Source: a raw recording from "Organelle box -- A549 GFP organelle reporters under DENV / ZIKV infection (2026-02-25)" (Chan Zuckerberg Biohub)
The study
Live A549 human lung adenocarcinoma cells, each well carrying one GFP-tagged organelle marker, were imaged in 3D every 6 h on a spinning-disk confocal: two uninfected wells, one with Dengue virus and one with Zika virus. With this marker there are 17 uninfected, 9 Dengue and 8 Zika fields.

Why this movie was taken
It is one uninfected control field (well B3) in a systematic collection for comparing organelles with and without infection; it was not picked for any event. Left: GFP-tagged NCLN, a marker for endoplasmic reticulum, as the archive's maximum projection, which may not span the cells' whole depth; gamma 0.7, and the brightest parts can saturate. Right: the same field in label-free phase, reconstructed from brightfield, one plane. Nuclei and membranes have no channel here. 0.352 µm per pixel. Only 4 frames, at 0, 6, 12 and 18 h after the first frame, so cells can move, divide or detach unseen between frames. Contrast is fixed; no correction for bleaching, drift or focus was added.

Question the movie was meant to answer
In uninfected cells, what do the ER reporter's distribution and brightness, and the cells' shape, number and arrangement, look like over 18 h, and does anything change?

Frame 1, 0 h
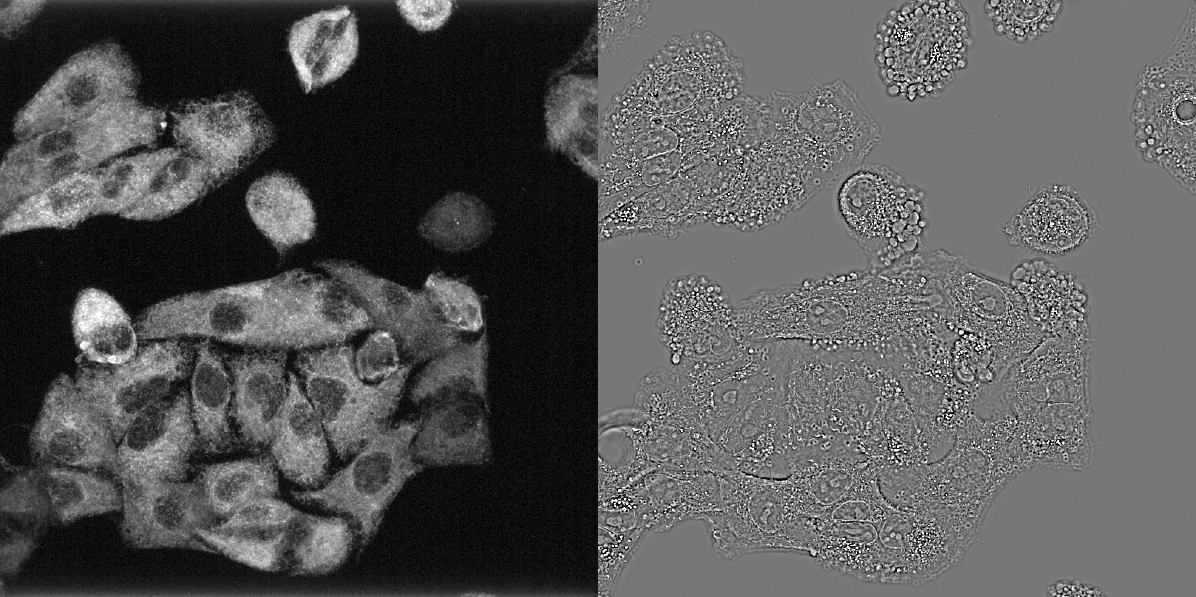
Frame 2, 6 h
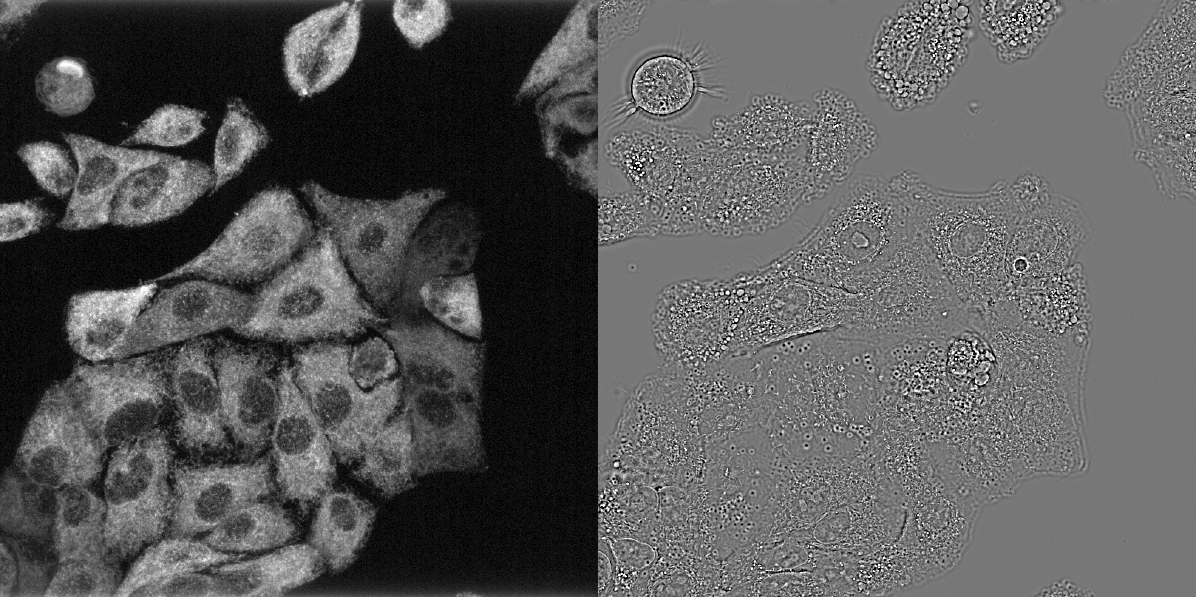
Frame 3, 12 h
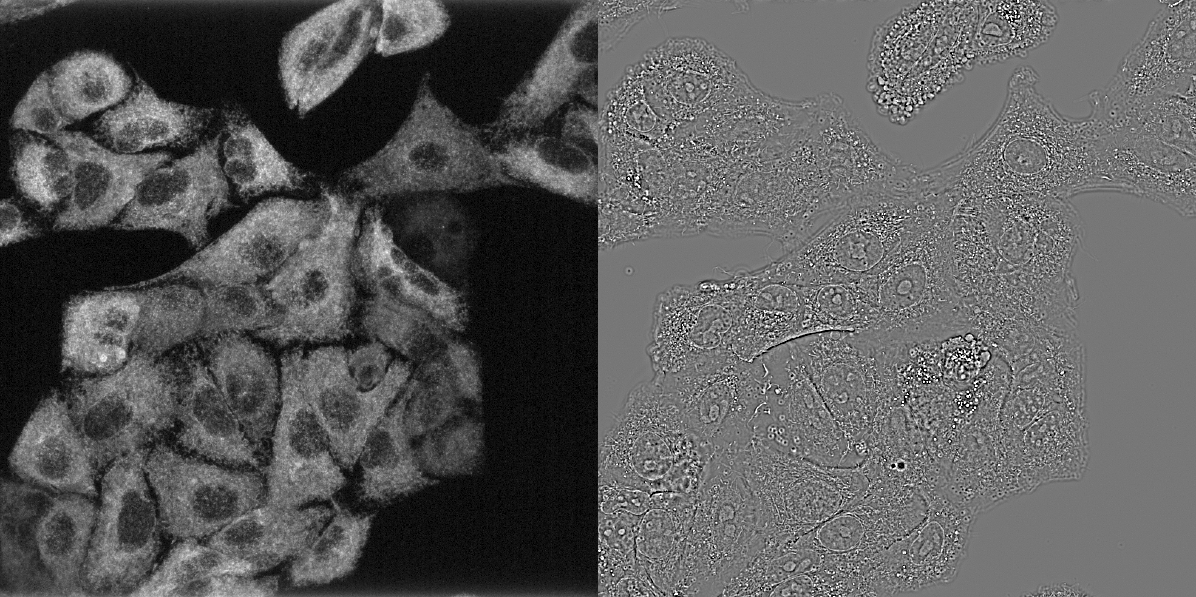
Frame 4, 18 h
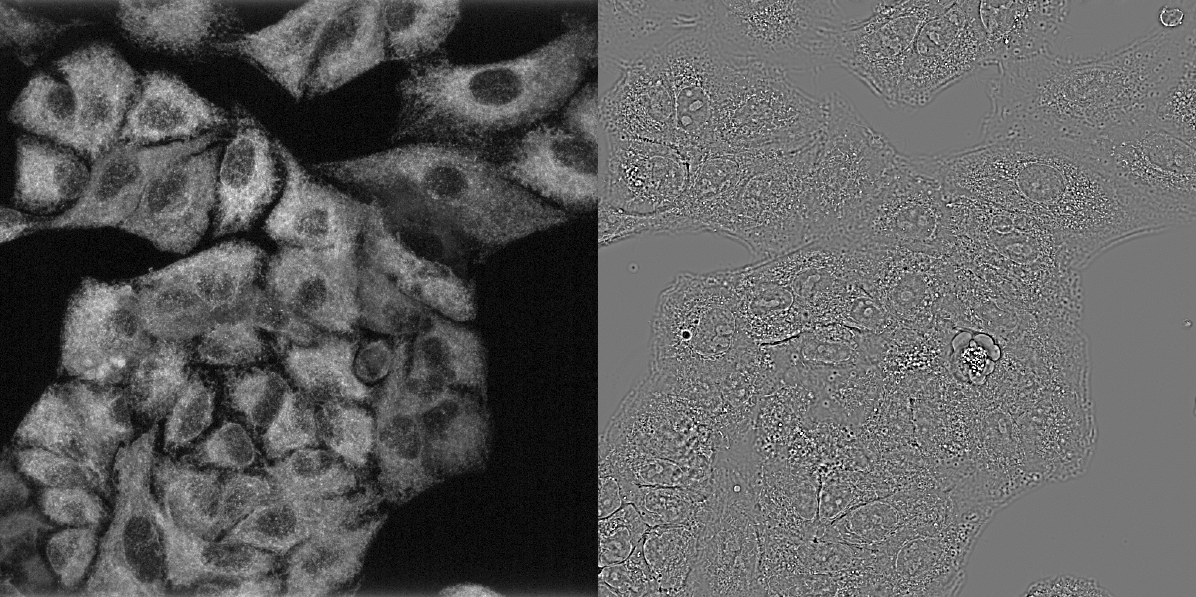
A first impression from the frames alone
A rounded, degenerating-looking cell stays embedded in the island for 18 h, possibly as a cell-in-cell structure. Seen: the cell is rounded and lobed in all four frames and keeps nearly the same place while its neighbours move, divide and change shape. Its NCLN goes from a bright rim to a dim disc, set off by a dark halo against the surrounding ER. In phase it turns granular at 12 h, then shows smooth blebs around a compact core at 18 h. Known: apoptotic epithelial cells often fragment or are extruded within hours, so 18 h of retention with remaining ER signal is long. Inference: it may have been engulfed by a neighbour (entosis or slow phagocytic degradation), or it may be a stalled extrusion sitting on top of the sheet. The granular neighbour could be the host. The notes consider death and extrusion but not engulfment.

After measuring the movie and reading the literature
Blebbing cell stays wedged among neighbours for 18 h
In an uninfected culture, one small rounded cell stayed at the meeting point of several neighbours in all four images over 18 hours, bubbling at its edges and losing its ER glow; it is more likely caught in a gap than swallowed by a neighbour, but the images cannot settle this.

What cannot be tested comes first: without the z-stack or a membrane marker, these images cannot show whether a host encloses this cell, and without a death marker they cannot show that it is dying. The projection could itself make a cell at a junction look enclosed, or hide thin cytoplasm above and below it.

What is seen: one small round cell, in one movie, in 4 of 4 frames. By hand-set centres it shifts about 2 µm per interval and about 1.5 µm net, with radius 8.6 falling to 7.7 µm. Identity across 6 h gaps is inferred. Its ER signal relative to the field is 0.84, 0.85, 0.81 and 0.61, so most of the loss comes late; field-wide bleaching is too small to explain it, but local focus is not excluded. The first reader's sequence needs correcting: blebs are present at 0 h and a granular core with blebs at 6 h.

Is it inside a neighbour? Evidence against: the upper halo is the ordinary intercellular gap, and moat pieces run into outside gaps or background in 3 of 4 frames at moderate thresholds. The neighbours around it differ in brightness. The likely host nucleus is oval at 0 and 6 h, not the crescent reported for entosis. Evidence for: the lower crescent is a separate pocket at 0-12 h; bright cytoplasm covers 7 of 12 sectors at 12 h; the halo is most complete at 18 h (93% of angles) and is then not joined to the outside at thresholds of 0.10 or below. The nucleus cannot be followed at 18 h. I favour a cell wedged at a junction (about 60%) over cell-in-cell (about 20%) or a perched or stalled extrusion (about 15%).

Persistence needs no host. Two isolated cells, one in an uninfected field and one in a Zika-well field, bleb with ER signal retained for 12-18 h. The Zika-field cell fades by a similar fraction, 0.81 to 0.62. Two cells do not give a rate. One further uninfected field has a compact body with a small ER ring inside an island at 12 and 18 h, also unproven. The wedged form was found in 0 of 5 other movies by eye; the automatic scan was too unspecific to back this up.

The record does not mention the cell and no paper was found. The nearest paper opened, PMC5624876, already describes slow degeneration of enclosed cells in adherent cultures. What remains new is a single unproven A549 candidate with an ordinary explanation, hence the low score. The original z-stack would settle it.

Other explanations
1. Cell-in-cell, complete or partial (entosis or engulfment), about 20%. For: round cell, separate lower pocket, wide wrap at 12 h, nearly complete halo at 18 h, granules gathered in the neighbour beside it, and a slow time scale like published entosis. Against: upper side open to the gap, unequal neighbours, no crescent nucleus at 0 and 6 h. No proven cell-in-cell case was available as positive control.
2. Stalled extrusion, or a cell perched on the sheet, about 15%. For: rounded and blebbing among neighbours. Against, weakly: neighbour ER does not fill the moat in the projection, but the projection may not span the depth.
3. Different cells at the same spot in successive frames, about 4%. Against: same place, size and bleb-plus-core look; for: 6 h gaps.
4. Display, bleaching or drift artefact for the cell itself, about 1%: it is seen in both independent channels. The apparent enclosure, in contrast, could be produced by projection.

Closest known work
Nearest: PMC5624876 (opened at passages): entosis in adherent A431 and MCF7 cells. Same: a round inner cell degenerating over many hours (stages about 1, 7, 3, 3 and over 24 h; 1.5-2% of cells). Differs: enclosure checked by electron microscopy, crescent host nucleus, other cell lines. Left as new: only one unproven candidate in A549 with an ER reporter.
PMC7810754 (opened at passages): apoptotic extrusion, typically about 60 min on small nonadhesive patches; the area stagnated over 6 h in alpha-catenin knockdown cells. Differs: laser-induced, actin-based.
PMC10329692 (opened at passages): stressed neuronal cells bleb and can recover, so blebbing does not prove death. Differs: cell type, ethanol.
PMC7448217 (opened at passages): airway epithelial cells ingest apoptotic cells. Differs: flow cytometry, no time-lapse.
PMC6695441 (abstract only): non-professional phagocytosis in 21 normal lines.
PMC6002405 (searched for A549, no match): CDKN2A limits homotypic cell-in-cell formation in MCF7.

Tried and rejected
Automatic phase outline failed at 0 h. Whole-frame registration gave inconsistent shifts in phase. Systematic scan for textured bodies in six movies missed the main object at 12 h and flagged many ordinary granular areas; its printout was also cut off, so no rate is quoted. The polar moat score cannot tell vacuole from gap. Moat-to-gap joining depends on threshold: at 0.06 pieces are separate in all frames. An earlier argument that less of the rim faces the bright cell at 18 h was narrowed: the wrap is about 4, 5, 7 and 4 of 12 sectors, so it first rises.

